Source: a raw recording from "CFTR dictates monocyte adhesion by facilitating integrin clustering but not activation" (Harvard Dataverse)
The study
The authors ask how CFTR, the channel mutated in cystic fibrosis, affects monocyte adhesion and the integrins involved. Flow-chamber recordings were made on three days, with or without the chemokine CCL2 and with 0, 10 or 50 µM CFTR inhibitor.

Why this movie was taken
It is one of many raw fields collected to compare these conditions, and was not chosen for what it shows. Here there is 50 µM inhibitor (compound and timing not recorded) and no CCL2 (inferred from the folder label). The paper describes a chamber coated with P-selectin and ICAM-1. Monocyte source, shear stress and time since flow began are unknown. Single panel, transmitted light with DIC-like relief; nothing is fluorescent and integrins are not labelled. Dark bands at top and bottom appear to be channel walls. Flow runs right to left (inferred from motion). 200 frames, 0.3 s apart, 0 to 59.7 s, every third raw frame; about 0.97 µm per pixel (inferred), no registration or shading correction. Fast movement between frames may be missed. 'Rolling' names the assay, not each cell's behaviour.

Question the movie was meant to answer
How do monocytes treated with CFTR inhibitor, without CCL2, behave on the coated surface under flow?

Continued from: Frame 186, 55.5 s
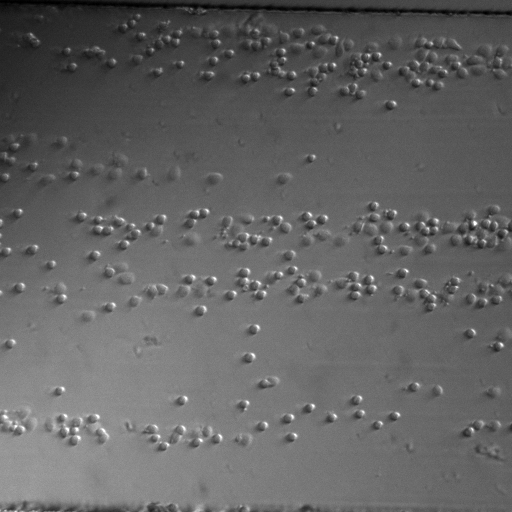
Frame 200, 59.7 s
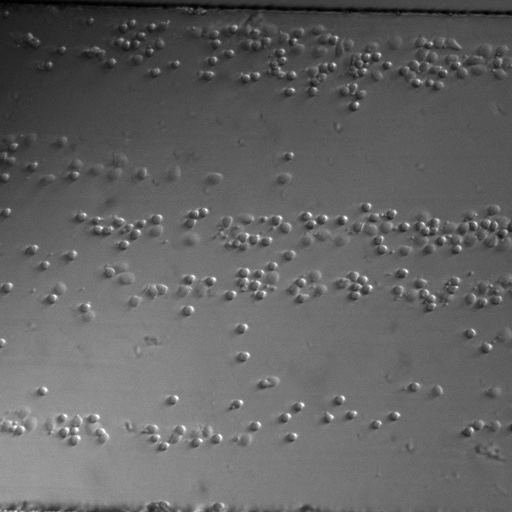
Contact with a bound cell does not guarantee capture. In the lower central band a round monocyte reaches a pale, spread cell, slows to about 5 µm/s around 58 s, then rolls past its flank at roughly 8 µm/s while the spread cell stays put. Any cell-cell bonds there were probably too few or too brief to stop it.

Crowding still redistributes round cells over firmer ones. In the same band, two move about 17 µm and join the next group, leaving a pale cell exposed and unmoved. Near the upper wall, several round cells again shift downstream and regroup, while a lone roller travels about 36 µm at 8 to 9 µm/s to the edge of a clump.

Isolated rollers range from about 1 to 9 µm/s. The held pair stays fixed, and over the minute its upstream cell has gradually lost about 40% of its relief, as do several other held round cells, while rollers keep theirs. These cells are probably flattening where they stand, as integrin-supported spreading would produce. Rolling, slipping, recapture and stable adhesion thus coexist without added CCL2. Integrin support remains inferred, and assigning any of this behaviour to CFTR inhibition requires the untreated fields.

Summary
Monocytes under flow roll while short-lived bonds, probably PSGL-1 with P-selectin, break and re-form. Holding still usually needs activated β2 integrins on ICAM-1. Both states persist here for the whole minute, and holding dominates: in any 6 s window about four fifths of the tracked round cells move less than 2 µm. Isolated rollers mostly travel at 1 to 8 µm/s, typically 2 to 3 µm/s, while a touching pair, the pale, spread cells and many round cells stay fixed.

Round monocytes in the crowded bands are exchanged repeatedly. Clusters give way at about 9 s and 15 s, the second at about 60 µm/s over roughly 95 µm, and the freed cells pile up or brake downstream. Similar slips, short hops and regrouping continue to 59.7 s. Spread cells usually remain when round neighbours leave, probably because they have more integrin-supported contact. New cells appear beside bound ones (1.2, 6.6, 21.9 and 37.5 s), consistent with the secondary capture known in monocytes through L-selectin and PSGL-1 (PMC6527602), but some contacts last under a second (42.3 to 42.9 s).

Several held round cells flatten in place, so adhesion is probably still maturing.

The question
The movie answers partly. With CFTR inhibitor and no added CCL2, these monocytes still attach, roll, slip, are recaptured and, in most cases, hold for many seconds. Comparing 0.0, 31.5 and 59.7 s shows the rollers' progress against the fixed pair and spread cells; 14.1 to 17.1 s shows release and recapture.

It cannot say what the inhibitor does. In three 6 s windows per field, crisp cells were nearly still in 77 to 81% of cases here, but in only 4 to 9% in two other fields with the same inhibitor and 51 to 60% in a third. In two untreated fields from the same day it was 1 to 7%. Nothing here suggests that inhibition abolishes holding, but fields of one condition differ too much, and elapsed time and crowding are uncontrolled, so higher holding cannot be credited to it. In other work, CF monocytes have a defect in agonist-dependent integrin activation (PMC8699441), which a run without CCL2 does not directly test. The movie does not identify the integrin or prove its activation; binding of PSGL-1 alone can prime β2 integrins in HL-60 cells (PMC3849276), one route to holding without chemokine. Inhibitor timing and effectiveness, shear and cell source are unknown.

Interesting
1. Of 80 crisp round cells that stay fixed, 21 gradually lose more than a quarter of their relief, including the upstream cell of the touching pair, while rollers keep theirs on average. They may be spreading through integrins without added CCL2. Confidence is high for the change and moderate for spreading, since local focus could contribute. Test with interference reflection imaging and LFA-1- or Mac-1-blocking antibodies.

2. Rollers tend to keep characteristic average speeds: one stays near 2 µm/s all minute, another near 5 to 6 µm/s until about 49 s, and speeds in the first and second halves of 31 long tracks are correlated (rank correlation about 0.6). PSGL-1 number, cell size or local ligand density could set this. Confidence is moderate for the speeds and low for the cause. Test by tracking labelled cells over uniform P-selectin and measuring PSGL-1 and size.

3. Clusters release together, then are recaptured. Neighbours may share load, so a few failures spread through the group. Confidence is high for the motion and low for the mechanism, since a flow pulse or uneven coating is possible. Test by recording flow, mapping ligand, and blocking L-selectin after attachment.

